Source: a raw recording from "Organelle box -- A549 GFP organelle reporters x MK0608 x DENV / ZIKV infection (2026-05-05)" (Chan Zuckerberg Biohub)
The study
Live A549 human lung adenocarcinoma cells carrying one GFP organelle marker and one mCherry virus reporter are filmed with or without dengue or Zika virus, and with MK-0608, an inhibitor of viral genome replication, or its solvent DMSO.

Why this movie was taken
It is one of many fields, here uninfected cells with 30 µM MK-0608 (well G3), to compare with uninfected and Zika-infected cells in DMSO. Top left: GFP-tagged G3BP1, a stress-granule marker (maximum projection, which may not span the whole cell depth). Top right: label-free phase, one plane. Bottom left: mCherry pAL17, a Zika translocation sensor; from general knowledge, such sensors are anchored in the endoplasmic reticulum and move into the nucleus once cut by the viral protease. Bottom right: merge, GFP green, mCherry magenta. Spinning-disk confocal, 0.353 µm per pixel, only 4 frames, at 0, 6, 12 and 18 h after the first; cells can move, divide or detach unseen between them. Fluorescence is reduced in size, with fixed contrast and gamma 0.7; the brightest parts can saturate. Bleaching, drift and focus are uncorrected.

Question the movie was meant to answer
In uninfected cells given MK-0608, how are G3BP1 and the sensor distributed, and do they, or the cells' number and shape, change over 18 h?

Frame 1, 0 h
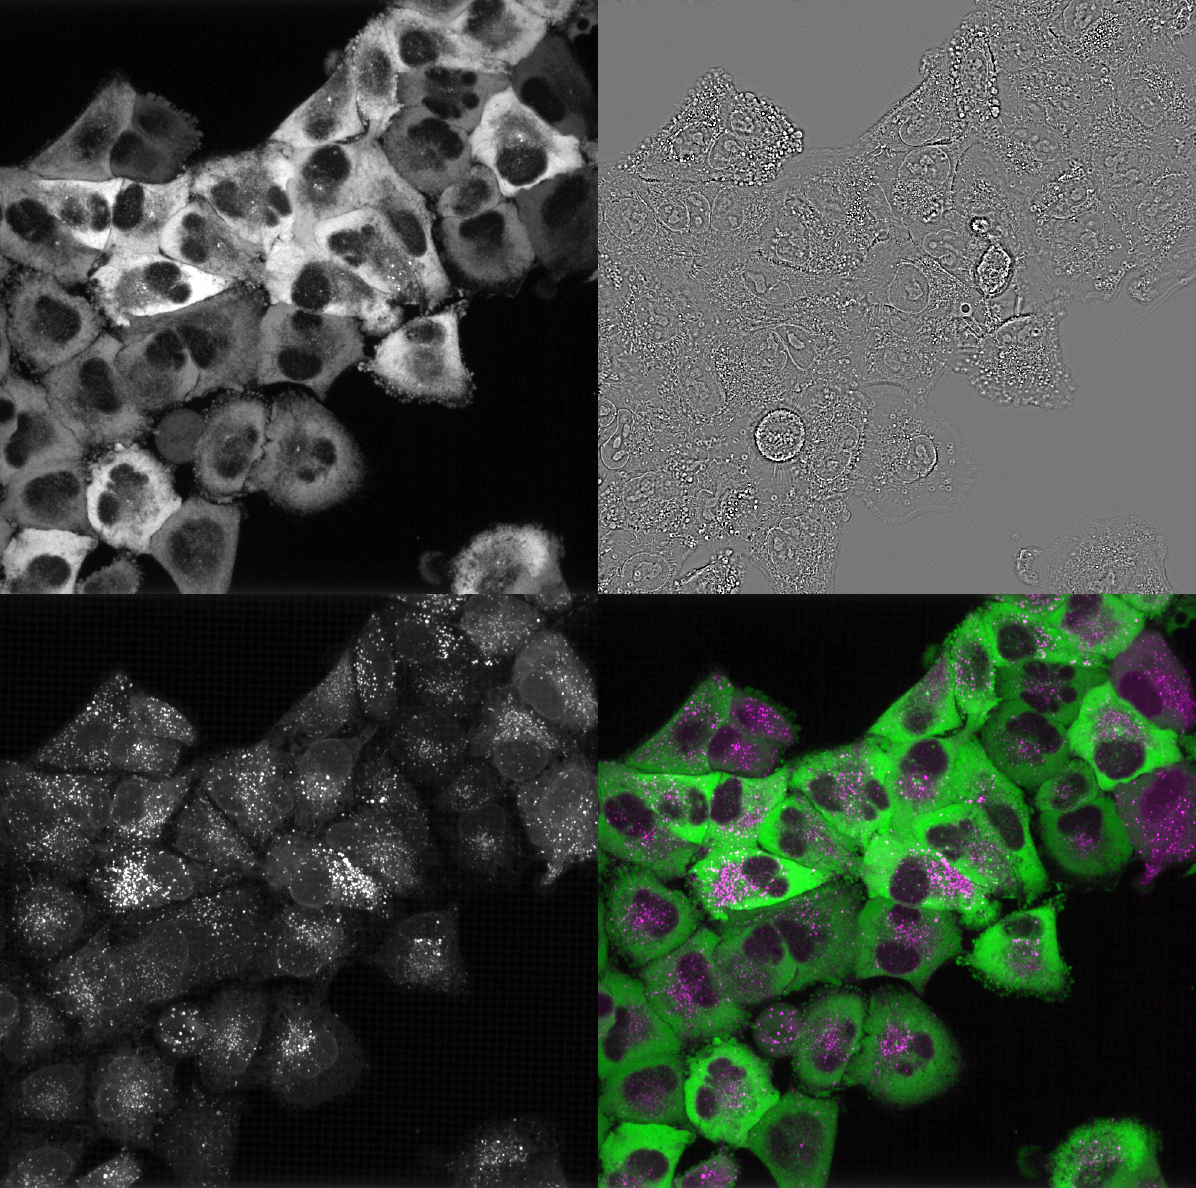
These A549 cells, an epithelial line from a lung adenocarcinoma, form a spread, cohesive sheet with free edges. G3BP1 is a cytosolic RNA-binding protein. When stress stalls translation initiation, it condenses with untranslated mRNA into stress granules; otherwise it stays dispersed. The sensor should remain on the endoplasmic reticulum unless Zika protease cuts it and frees mCherry to enter the nucleus. MK-0608, a nucleoside analogue, targets the viral polymerase, so with no virus present this well tests whether the drug itself stresses cells, redistributes either reporter or slows growth.

At this first time point most cells look unstressed. G3BP1 fills the cytoplasm and is largely excluded from nuclei, several of which look lobed or paired; its level varies widely between cells, probably reflecting unequal expression. Many cells hold one or two small G3BP1-channel specks, often beside the nucleus, too few to call a stress-granule response. The sensor gives a faint cytoplasmic haze, with nuclear rims in some cells that fit ER anchoring, and no clear nuclear filling. Its bright, often perinuclear puncta may be mCherry in lysosomes or aggregates, though this movie cannot identify them. One cell, about 17 µm across, is probably in mitosis: it has rounded up on fine retraction fibres, its G3BP1 is even with no nuclear shadow, and the sensor surrounds a darker centre without a nuclear rim. A shrunken, refractile body on the sheet is probably a dying cell; the field's one cluster of several G3BP1 specks coincides with it and may belong to it.

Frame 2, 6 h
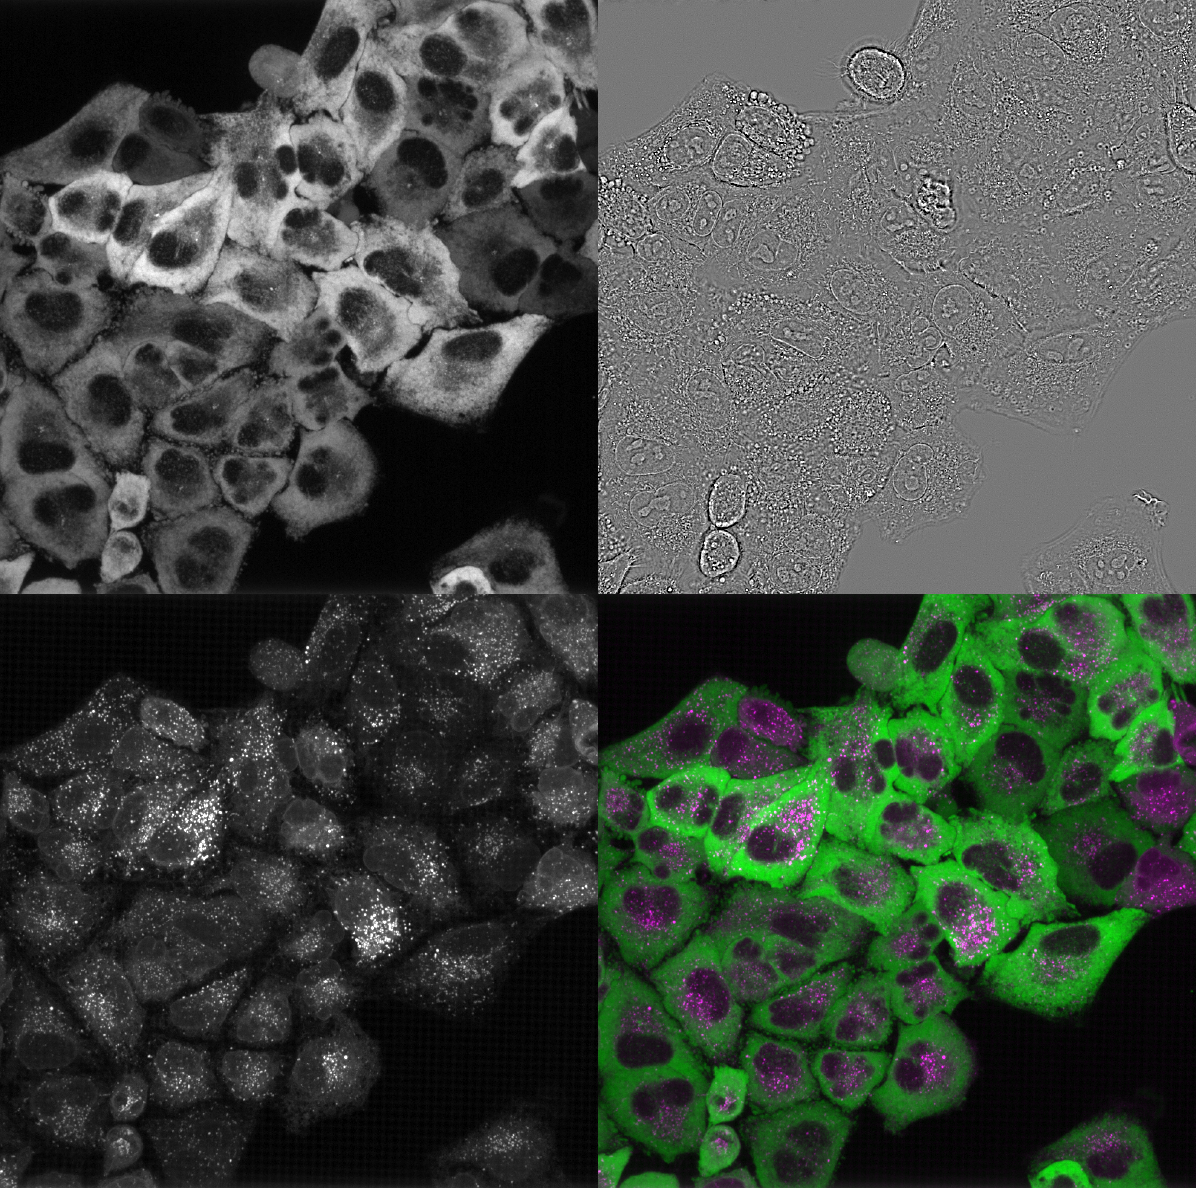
The sheet is still growing and moving under MK-0608, with no sign that the drug has set off a stress response. G3BP1 remains dispersed in the cytoplasm and excluded from nuclei, so translation has probably not stalled broadly, although a brief granule episode could fall between frames. The sensor keeps its puncta, haze and some nuclear rims without filling nuclei, as expected without viral protease.

Cells are still entering mitosis. One at the upper edge has rounded on retraction fibres, with even G3BP1 and a short bar inside that looks like a metaphase plate. Another, cut by the right border, is rounded too, its sensor-bearing membranes surrounding a dark centre. Two small, rounded, touching cells near where a bright, lobed-nucleus cell sat are probably new daughters, each with a small G3BP1-poor region that fits a re-forming nucleus. The earlier rounded cell has gone and small, flat cells crowd that area, as expected if it divided, though the division was not seen. Edge cells have spread, one extending a broad, smooth lamella where a beaded margin had been, and the sheet has filled the notch beside the upper-left group. The presumed dying cell is now a fragmented clump or was replaced by one, and the speck cluster seen with it is gone.

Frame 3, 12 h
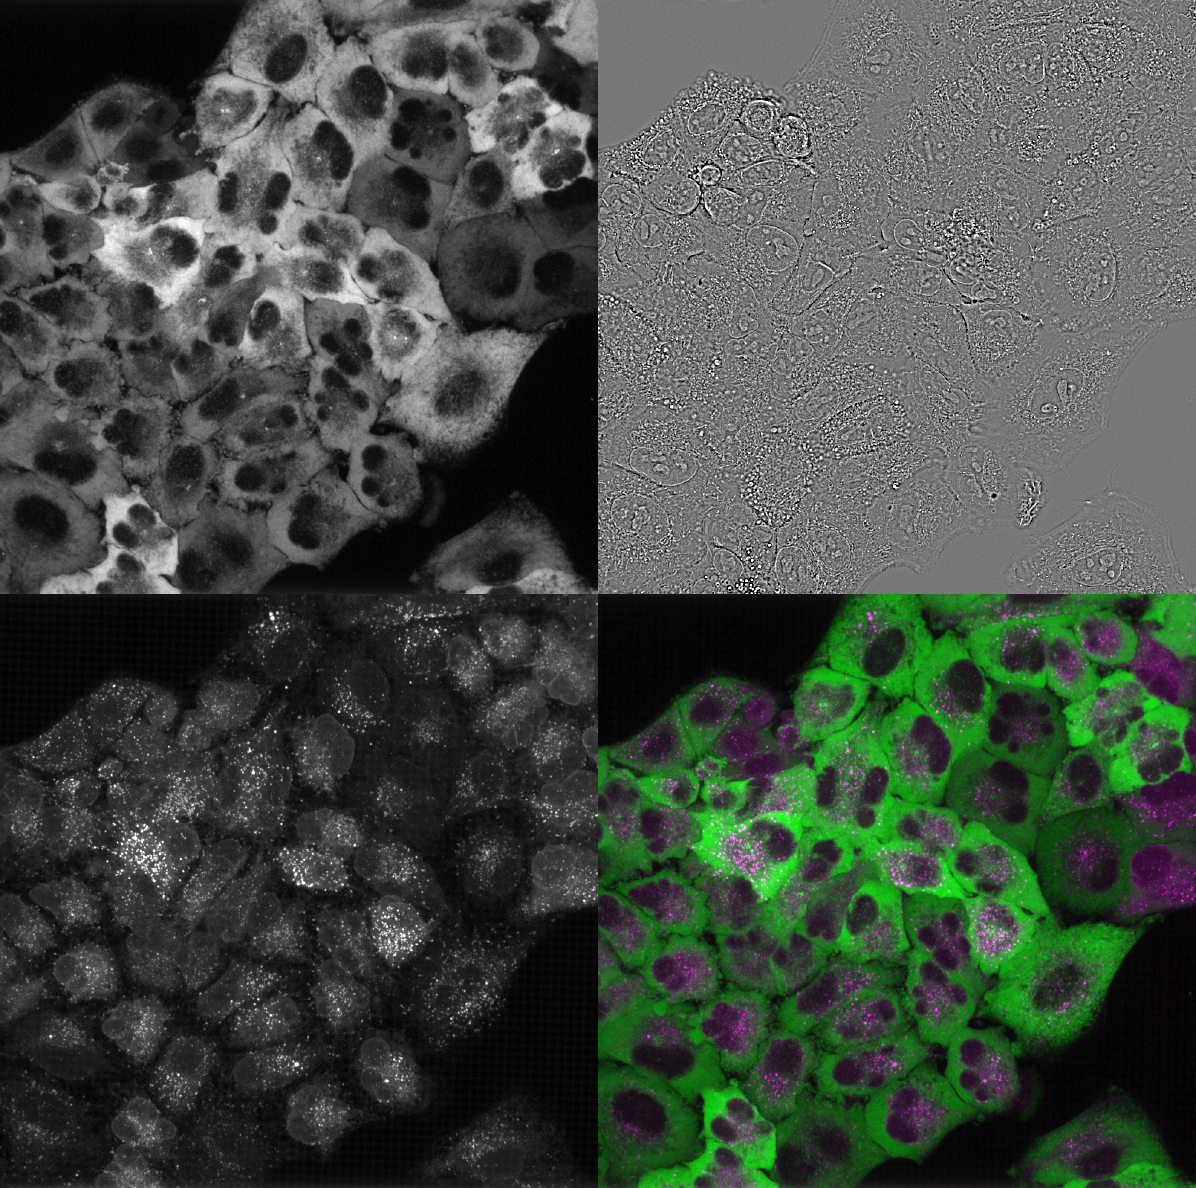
The sheet is still growing under MK-0608, its cells now more numerous and mostly smaller, although some may have moved in. The presumed daughters have flattened into the sheet, where two bright cells with lobed nuclei now sit, which strengthens the division reading and suggests that lobing is inherited or forms again as mitosis ends. Several more cells now have clustered nuclear lobes. That could reflect faulty chromosome segregation, but uninfected DMSO fields of this experiment also show many lobed nuclei, so the drug is not needed for it.

The upper-left group has probably divided almost in step. Where three cells sat there are now two adjoining cells of matching G3BP1, two flat G3BP1-dim cells, and two small round G3BP1-dim bodies, 10–12 µm across, where the beaded cell was; these last are probably its new daughters. Just below, two rounded G3BP1-bright cells have replaced a binucleate one, beside a small bright fragment that may be a dying cell or a product of uneven division.

An internal gap has closed and edge cells, including those of the lower group, have spread further. The cell rounded at the upper edge is gone, its place taken by spread cells.

G3BP1 stays dispersed apart from one or two specks beside some nuclei, and the sensor keeps its puncta and nuclear rims without convincing nuclear filling, so neither reporter shows a general response.

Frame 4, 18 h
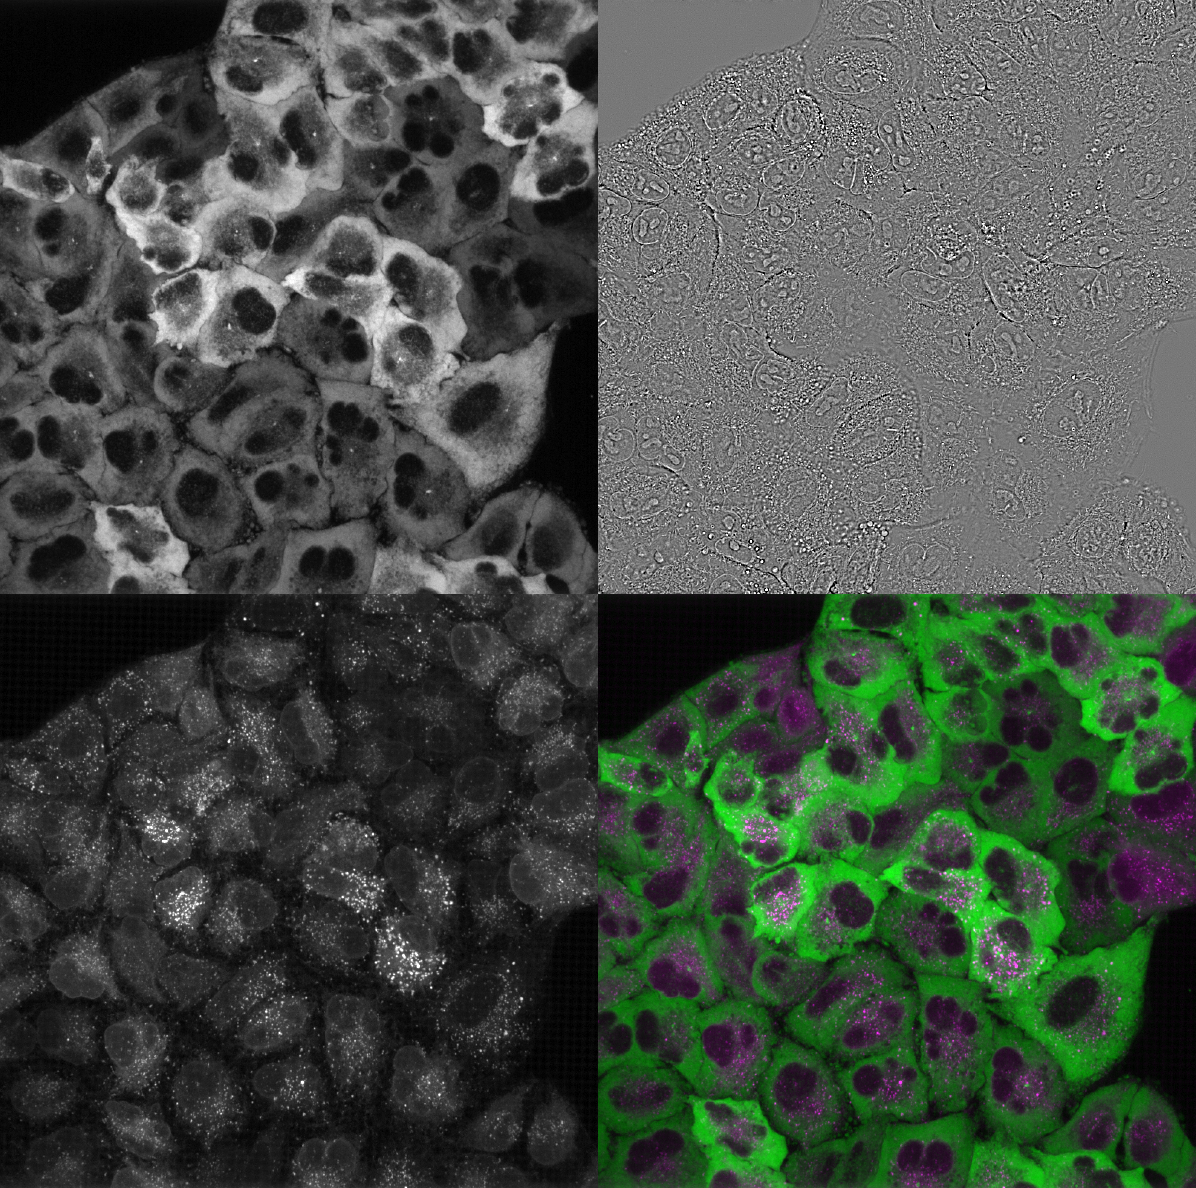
The sheet is still spreading at 18 h, and the reporters stay as they were, so MK-0608 alone has provoked no lasting stress-granule response. G3BP1 remains dispersed outside nuclei; many cells carry a single small speck, often beside the nucleus, as cells in uninfected DMSO fields do. The sensor keeps its puncta and rims, and nuclei on average hold no more of it than the cytoplasm around them, as at 0 h; faint haze over some nuclei may be ER above or below them rather than released mCherry.

Cells from the main sheet and the lower group have met, closing most of the gap between them. Two adjoining cells of similar G3BP1 level now sit where a single spread cell of the lower group was, probably its daughters, though a neighbour could have moved in. Two G3BP1-bright cells with dense sensor puncta lie near where one such cell was, which may be another division that shared out its puncta.

In the upper-left group the two round bodies have given way to two more nuclei in flatter, G3BP1-dim cells, which supports their being daughters that survived. The shrunken G3BP1-bright cell or fragment remains. Clustered nuclear lobes persist in cells that still look healthy and spread, so lobing is not promptly lethal.

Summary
These A549 cells form a cohesive sheet that grows by division and spreads at its free edges. G3BP1 stays dispersed in the cytoplasm unless stalled translation drives it into stress granules, and the sensor stays on the ER unless viral protease cuts it; a comparable reporter with a nuclear localization signal moves to the nucleus once cut [PMC9640912]. With no virus present, MK-0608 has no viral polymerase to block, so the well tests the drug's effect on the cells.

At 0 h G3BP1 was cytoplasmic and largely outside nuclei, and the sensor showed puncta, haze and some nuclear rims. One cell was rounded, probably in mitosis, and a shrunken one was probably dying. By 6 h two touching round cells, probably daughters, had appeared, two more cells had rounded, one with a plate-like bar, and edge cells had spread. By 12 h the daughters had flattened, an internal gap had closed, and the upper-left group had gone from three cells to six, probably by division. By 18 h the main sheet and lower group had met. Both reporters kept their distributions throughout, and many nuclei were lobed.

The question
The movie largely answers this. All four frames show G3BP1 dispersed apart from a few specks, and the sensor in haze, puncta and nuclear rims. The median nuclear-to-surrounding sensor ratio stayed at 0.9–1.0, as in two uninfected DMSO fields (0.8–1.1), but rose from 0.9 to 3.4 over 18 h in a Zika-infected DMSO field. Compact G3BP1 specks numbered 7–17 per 10,000 µm² here and 8–13 in DMSO, but rose about tenfold, from 11 to 113, in the Zika field. So neither reporter redistributed, though a granule episode between frames could be missed. Cell number rose, by eye, from about 44 to about 70, while cover of the field rose from 67 to 88%, so cells spread at the edges yet became on average about a fifth smaller; migration may contribute. Nuclear counts, approximate because lobes split, rose 1.4- to 1.8-fold in three MK-0608 fields and 1.4- to 1.7-fold in the two DMSO fields, and lobed nuclei were common in both. No slowing or added lobing is evident, but one well per condition cannot exclude a modest effect.

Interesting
1. Nuclear lobing persists. A G3BP1-dim cell at the upper right has a similar cluster of nuclear lobes in every frame, probably the same cell, so it may have survived 18 h without dividing. Lobing is also common in DMSO, so it probably belongs to these cells rather than the drug; it could come from faulty segregation, failed cytokinesis or nuclear-envelope defects. I am confident of the lobing but not its cause. A DNA or lamin label, filmed every few minutes with and without drug, would test this.

2. Sensor puncta occur in most cells but are densest in a few, often beside the nucleus. Here those cells tend to be G3BP1-bright, but the link is weak and absent in the other uninfected fields, so it is probably a local, perhaps clonal, coincidence. The puncta may be lysosomal turnover of the sensor, since mCherry keeps fluorescing in lysosomes [PMC3931630]. The uneven pattern is clear, the explanation a guess. LysoTracker or LAMP1 co-labelling and blocking autophagy would test it.

3. Several free edges were beaded at 0 h, and most were smoother by 18 h. DMSO fields had beaded edges too, so the drug is not the cause, and the cells may have been recovering from handling or retraction. I am moderately sure of the trend; some edges stayed beaded. Earlier imaging, frequent frames and mock-handled wells would test it.

